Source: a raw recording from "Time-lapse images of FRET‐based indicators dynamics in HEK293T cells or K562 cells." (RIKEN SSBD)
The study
The collection tests FRET indicators for binding between cells by clustered protocadherins, adhesion proteins involved in neuronal self-recognition. It compares original with optimized linkers, and matched with mismatched protocadherin pairs.

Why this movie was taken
It is one of several recordings of the matched γB2-γB2 pair with optimized linkers. Two separately transfected populations of live human HEK293T cells were mixed and imaged 24 h later: one expresses mouse γB2 with the donor mTurquoise2 in EC1, the other γB2 with the acceptor Venus in EC5; both lack the intracellular domain. Confocal close-up of one donor-acceptor contact, 60x, single plane. Top, cyan: donor (405 nm excitation). Bottom, yellow: acceptor excited directly at 515 nm, not a FRET channel. Both panels show the same 27.6 x 7.2 µm field (0.046 µm per displayed pixel, raw 0.138). 60 frames, about 1.03 s apart, 0 to 61.0 s. Between frames 10 (9.3 s) and 11 (10.3 s), a full-power 515 nm pulse was aimed at an undrawn 2.8 µm circle, about 64% from left and 42% from top. Lightly smoothed; fixed contrast per channel; no drift or fading correction; brightest donor pixels saturate.

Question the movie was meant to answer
Does donor or acceptor signal change after the pulse, where, and how does it behave afterwards, as a test for FRET at the contact?

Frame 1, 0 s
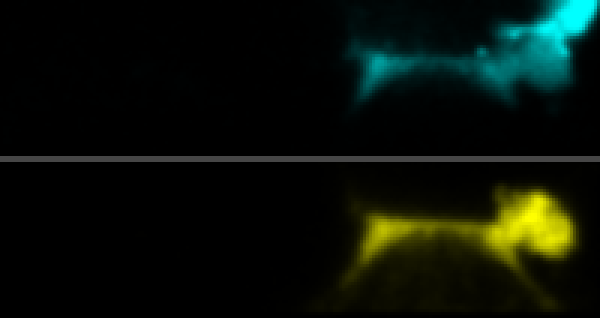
Two HEK293T cells are held together by γB2 protocadherins reaching across the gap between them. In structural studies, clustered protocadherins of the same isoform bind antiparallel through EC1-EC4. This should bring mTurquoise2 in EC1 of one cell's protein close to Venus in EC5 of its partner. If they are close enough, Venus drains energy from the excited donor. Destroying Venus locally should then brighten mTurquoise2 there, and any later change could reflect exchange of γB2 into or out of the spot.

Before the pulse, a contact is already established. Donor and acceptor share a roughly 9 µm junction that thickens at its left corner, the pulse target, and merges on the right into a broad lobe. Venus-γB2 is more concentrated here than along the acceptor cell's free edges, which run down from both ends as faint lines, so binding has probably trapped it at the junction. The lobe may be a contact sheet tilted into the focal plane or folded, overlapping membrane. The saturated donor pool beyond it has little matching Venus, so it is probably donor-cell protein outside the contact.

This overlap shows that both partners are present, but it cannot show molecular proximity. FRET remains untested.

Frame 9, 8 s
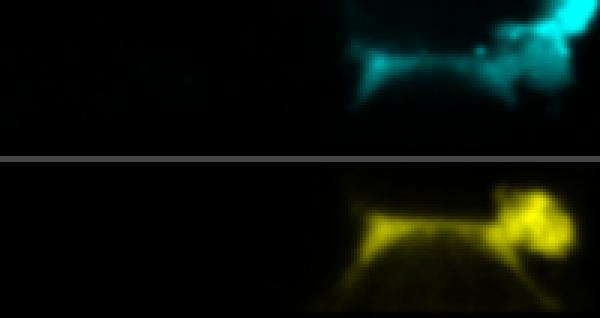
The contact holds steady over these 8 s: the thickened left corner, the thin junction and the broad lobe keep their shapes and positions, and the two membranes neither separate nor visibly extend their contact. mTurquoise2-γB2 and Venus-γB2 also keep their distributions, with only frame-to-frame flicker, including at the corner about to be pulsed. This fits an adhesion that formed during the 24 h of co-culture and is now close to steady state. Individual γB2 molecules may still be diffusing or swapping partners, since balanced exchange would leave the intensity unchanged.

Routine scanning is probably already costing a little Venus: corner and lobe both lose about 3-4%, gradually and together, while the donor stays within about 1%. This still gives a usable baseline. An abrupt, local change in either fluorophore right after the pulse would be hard to blame on drift, membrane movement or this gradual fading. FRET is still untested, because steady donor brightness is expected whether or not Venus is quenching it.

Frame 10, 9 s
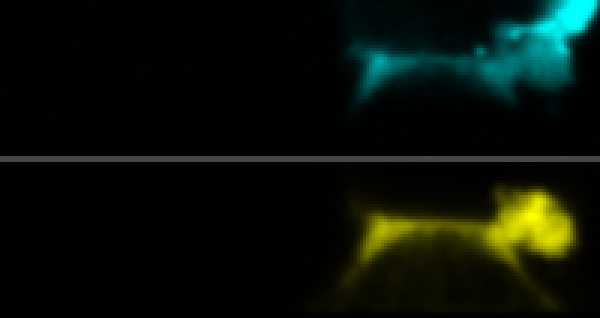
The junction is unchanged in this last frame before the pulse. Both γB2 populations stay where they were, and the small donor differences along the thin stretch and lobe are no larger than earlier flicker. The two cells therefore enter the test with a stable adhesion, and the left corner holds plenty of both mTurquoise2-γB2 and Venus-γB2.

A small mTurquoise2 spot just on the donor cell's side of the junction, near the lobe, also stays in place and has no distinct Venus counterpart. It is probably donor γB2 in a vesicle or small membrane cluster that is not paired with the acceptor cell, though one plane cannot tell which.

If the corner's donor is being quenched by bound partners, losing Venus there should raise mTurquoise2 in the same place by the next frame, while the distant lobe acts as an unbleached comparison. No such evidence exists yet.

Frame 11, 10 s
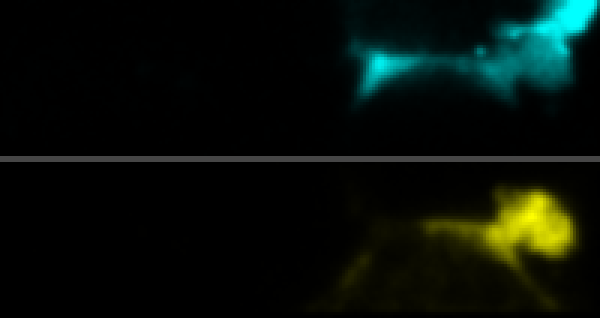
MTurquoise2-γB2 at the left corner brightens within one frame of the pulse, by about 45%, just as Venus there falls to about a tenth of its former level, close to the dim haze of the cell interior. This opposite change is what acceptor-photobleaching FRET predicts, and the first evidence here that many γB2 partners probably hold their fluorophores within nanometres across the cell gap, as expected for antiparallel binding.

The distant lobe keeps about 97% of its Venus and shows no donor rise, so a general change in excitation or focus is unlikely. The donor corner also keeps its shape, which argues against membrane movement or rapid delivery of new γB2. Bleached Venus-γB2 is probably still bound, only dark. Conversion of Venus into a cyan-emitting form is not favoured as the main source: where similar amounts of Venus are lost, the rise is larger where more donor was present. Direct brightening of the donor remains possible, since yellow-exciting light raised other cyan proteins by 10-15% without any acceptor (PMC3072413). A mismatched pair would test both.

Venus loss reaches about half a micrometre past the nominal circle into the thin junction, probably through beam spread or diffusion during the pulse.

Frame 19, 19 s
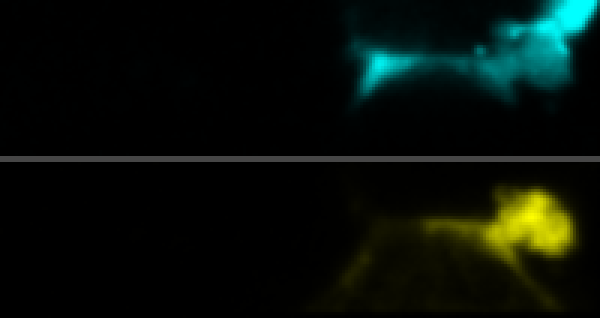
The γB2 contact keeps its bleached patch almost unmixed for 9 s. mTurquoise2 at the left corner stays nearly half brighter than before the pulse, while Venus there creeps only from about 10% to 13% of its earlier level. With so little intact Venus arriving, the donors have few new acceptors to quench them, so the persistent donor signal fits lasting loss of FRET rather than a brief flash from the pulse.

The edge between dark and intact Venus in the thin junction holds its position and its width. LI-cadherin, another cadherin without cytoskeletal anchoring, moves at about 0.12 µm²/s inside HEK293 contacts (PMC3478510), enough to blur such an edge by over a micrometre in this time. Trans binding alone may therefore not hold Venus-γB2 so firmly; cis assembly into lattices probably helps. The related γB4 without its intracellular domain does form an ordered zigzag between cells (PMC11830823). Because γB2 here also lacks that domain, anchoring through it cannot explain the retention. The sparse returning signal could be a small mobile pool or slight Venus recovery from a reversible dark state. The lobe's donor stays steady, while its unbleached Venus fades by only 2-3%.

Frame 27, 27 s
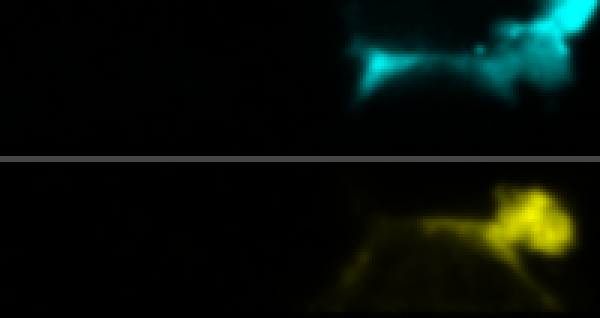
The γB2 adhesion still holds its bleached patch 17 s after the pulse. Venus at the left corner remains a faint trace, no stronger than at 19 s, and its edge with intact Venus in the thin junction has neither shifted visibly along the contact nor softened. Longer stability strengthens the case that most acceptor γB2 is immobile here: spread of less than about 0.3 µm in this time would imply effective diffusion well below 0.01 µm²/s, far slower than typical free membrane proteins. The weak trace could be a small unbound pool entering from the acceptor cell's adjoining free edge, but its source cannot be resolved.

The contact is not perfectly still: the thin junction has bowed about 0.1 µm toward the donor cell and carries its γB2 with it. Venus in the unbleached lobe has faded about 5% since the pulse, probably mostly through scanning.

mTurquoise2 stays bright at the corner, so requenching is undetectable. This does not mean the bonds have broken, because a donor bound to dark Venus is also unquenched. Nor does it show that donor γB2 is immobile, since donors could exchange without changing total brightness.

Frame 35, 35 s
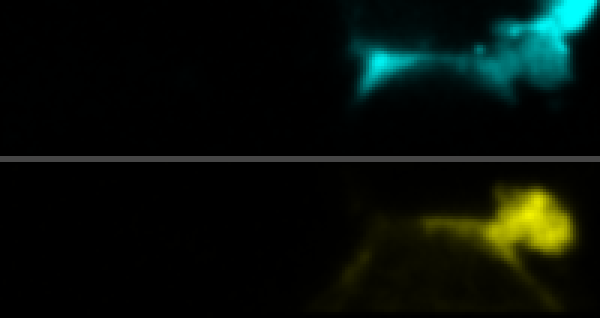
The γB2 adhesion still keeps its bleached patch 25 s after the pulse, even though the thin junction has by now bowed a little over 0.1 µm toward the donor cell. The protein array moves with the membranes rather than mixing within them: the corner's Venus trace has not grown, its boundary with intact Venus keeps its sharpness, and mTurquoise2 at the corner stays bright.

The trace rose only in the first several seconds after the pulse and is now flat, even when judged against the slow fading of the unbleached lobe. This suggests that any freely mobile Venus-γB2 is a small pool that has already mixed in, leaving a bound majority that hardly exchanges; slight early recovery from a dark state would also fit. This need not mean that each bond lasts 25 s. Single cadherin-family bonds are often short-lived, but in a dense array a released γB2 would probably rebind nearby before it could wander off, keeping the patch fixed while bonds turn over.

The lasting donor gain still fits relief from FRET, but its persistence alone cannot exclude a stable cyan-emitting Venus product or lasting brightening of the donor by the pulse.

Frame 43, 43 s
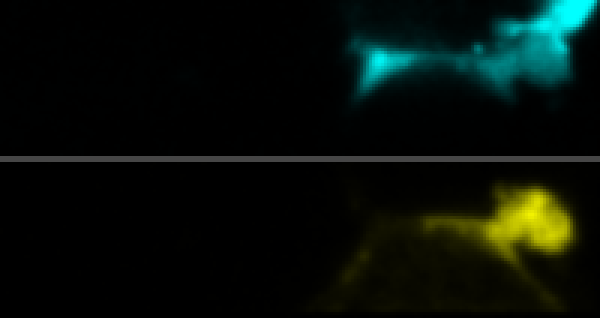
The donor cell brings a small mTurquoise2 body close to the contact: at 36 s a faint, round spot appears abruptly 0.7-0.8 µm behind the middle of the thin junction, lingers there until about 41 s, and is gone by 43 s. It has no Venus counterpart, so it is probably a vesicle or membrane fold carrying donor γB2. It may have moved out of the focal plane, since no local brightening of the junction shows that it fused.

The bleached patch persists 33 s after the pulse. mTurquoise2 stays bright at the corner, Venus there stays a faint trace, and its boundary in the thin junction stays sharp. The acceptor cell still carries dim Venus-γB2 along its free edge beside the corner, yet the corner does not fill in. Probably dark Venus-γB2 still occupies most donor partners there, leaving few free sites, and the sparse edge pool may also supply too few.

The older, brighter donor spot near the lobe keeps its place relative to the junction as both drift about 0.2 µm toward the donor cell, which favours a tethered cluster or docked vesicle. Venus in the unbleached lobe has faded about 8% since the pulse, probably mostly by scanning. Such fading could hide a small recovery at the corner, but not a large one.

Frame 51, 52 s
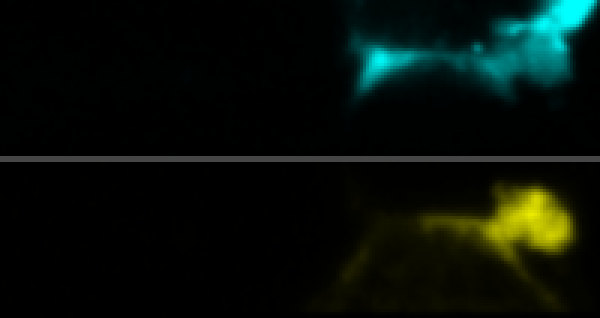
The γB2 adhesion retains its bleached patch 42 s after the pulse while the whole junction keeps shifting, now about 0.25 µm toward the donor cell. mTurquoise2 stays bright at the left corner, Venus there is still only a faint trace, and its edge with intact Venus has moved about 0.1 µm along the thin junction without widening. Nearby contact features slide the same way, so this is probably movement of the membranes carrying the array. If mixing has stayed within about 0.3 µm, effective diffusion of most acceptor γB2 along the junction is probably near 0.001 µm²/s or slower, which tightens the earlier limit and again suits a crowded array where released molecules quickly rebind.

Neither cell visibly replaces the dark acceptors by another route. Endocytosis of bleached Venus-γB2 and delivery of new protein typically take minutes or longer, so this interval is probably too short to show turnover. On the donor side, a small mTurquoise2 spot is visible again behind the thin junction at about 45-49 s and then fades, as expected if a vesicle moves in and out of the focal plane.

The lobe's Venus is now about 10% dimmer than just after the pulse, but the corner's donor gain persists, as expected for lasting loss of FRET within an intact adhesion.

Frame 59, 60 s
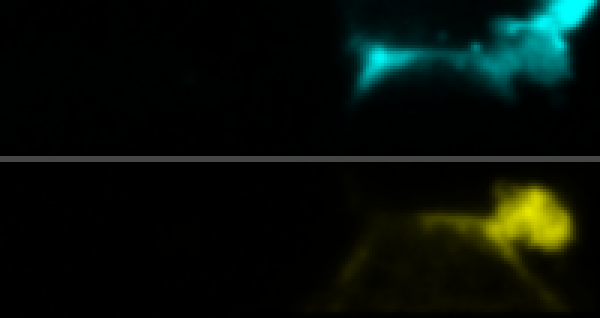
The γB2 adhesion still separates bleached from intact acceptors 50 s after the pulse: mTurquoise2 stays nearly half brighter than before the pulse at the left corner, Venus there is still only a faint trace, and the boundary with intact Venus in the thin junction stays sharp. Most bleached acceptors have therefore not been replaced, probably because γB2 bound across the gap is retained in a dense array. The array travels with the membranes, which have bowed nearly 0.3 µm toward the donor cell.

The small mTurquoise2 spot behind the thin junction returns at about 53-55 s and is distinct again at 57-60 s, when it sits 0.8 µm from the contact. The donor cell therefore seems to keep a vesicle or membrane fold nearby, without visibly adding it to the junction.

The two cells together largely answer the test. Local Venus loss was followed at once by a local and lasting donor rise, which supports FRET at the contact. Because each cell makes only one fluorophore, cis pairing within one membrane cannot explain FRET here; if the gain is FRET, the γB2 proteins meet across the gap. The gain corresponds to an apparent efficiency of roughly 30%, subject to background correction. Mismatched pairs remain necessary to exclude light-induced changes in the fluorophores and show isoform specificity.

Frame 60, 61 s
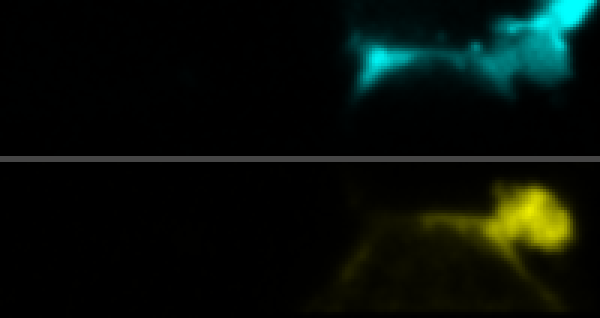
The γB2 adhesion does not change in this last second, which is the true end of the recording at 61 s. mTurquoise2 stays bright at the bleached corner, Venus there remains a faint trace, and its boundary with intact Venus in the thin junction holds. The small mTurquoise2 spot still sits just behind the thin junction, and the small donor differences along the junction and lobe are ordinary flicker.

About 51 s after the pulse, the acceptor cell has still not visibly refilled the corner, consistent with most Venus-γB2 being retained by trans binding in a dense array. The donor therefore has no detectable new quenching.

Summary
Two HEK293T cells adhere through γB2 on facing membranes, expected to pair antiparallel and bring mTurquoise2 near Venus. From 0 to 9 s both proteins keep a stable distribution along the junction. At 10 s the pulse removes about 90% of Venus from the left corner and mTurquoise2 there brightens by about 45%, as expected if donors lose their energy acceptors. Through 61 s the donor stays bright, and intact Venus-γB2 barely refills the corner: the trace rises from about 10% to 13% of the starting level within roughly 10 s, then stays flat. Most acceptor γB2 is therefore probably retained by trans binding in a dense array, although single bonds may break and re-form within it. A related protein, γB4 without its intracellular domain, forms an ordered lattice between cells (PMC11830823).

The contact is not rigid. The junction shifts about 0.25-0.3 µm toward the donor cell, mostly after 19 s, and the bright donor spot near the lobe moves with it and slightly along it. Venus in the unbleached lobe dims gradually, by about 15% over the movie, probably mostly through scanning. Diffusion limits are therefore rough, but the boundary does not widen, so slow exchange stands.

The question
Yes: Venus falls and mTurquoise2 rises at the pulsed corner and its tapering arms, as the 0 and 10 s frames show. The donor gain follows the Venus loss into the adjoining junction, while the distant lobe shows no jump. Frames at 27, 52 and 61 s show both changes lasting, with no clear further Venus recovery or requenching. The movie clearly answers where and how the signals change, but only partly establishes FRET. Venus photoconversion is unlikely to be the main source, because the donor rise tracks how much donor was present, but light can also brighten cyan proteins directly (PMC3072413). In two recordings of the same pair with original linkers, the donor rose only about 13-19% after a similar Venus loss, against about 29-48% in this and three other optimized-linker recordings. Light artefacts alone therefore probably do not explain the gain. The corner is not saturated after the pulse, and its gain implies an apparent efficiency of roughly 30%; mismatched pairs and background-corrected intensities are still needed. The Venus fading could hide a small recovery, but not a large one.

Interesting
1. The acceptor cell's free edge beside the corner keeps a distinct Venus segment. By 61 s it lies about 0.3 µm nearer the corner and only about 10% dimmer, much as expected from membrane drift and scanning fade. Edge γB2 may thus also be slow, perhaps in clusters, when a free pool should have spread. Confidence is low; bleaching equal spots on free edge and junction would test it.

2. A small mTurquoise2 spot without Venus appears 0.7-0.8 µm behind the thin junction at 36-41 s, vanishes by 43 s and comes and goes until the end. It may be one donor vesicle crossing the focal plane, or several. Its appearance is clear, its identity a guess; z-stacks with an endosome marker would show which.

3. A very bright donor pool adjoins the lobe with little Venus. It might be a γB2 contact between two donor cells, or folded or overexpressing donor membrane. Its mismatch with Venus is clear, its identity a guess; z-stacks with a membrane dye and a wider field would show which.

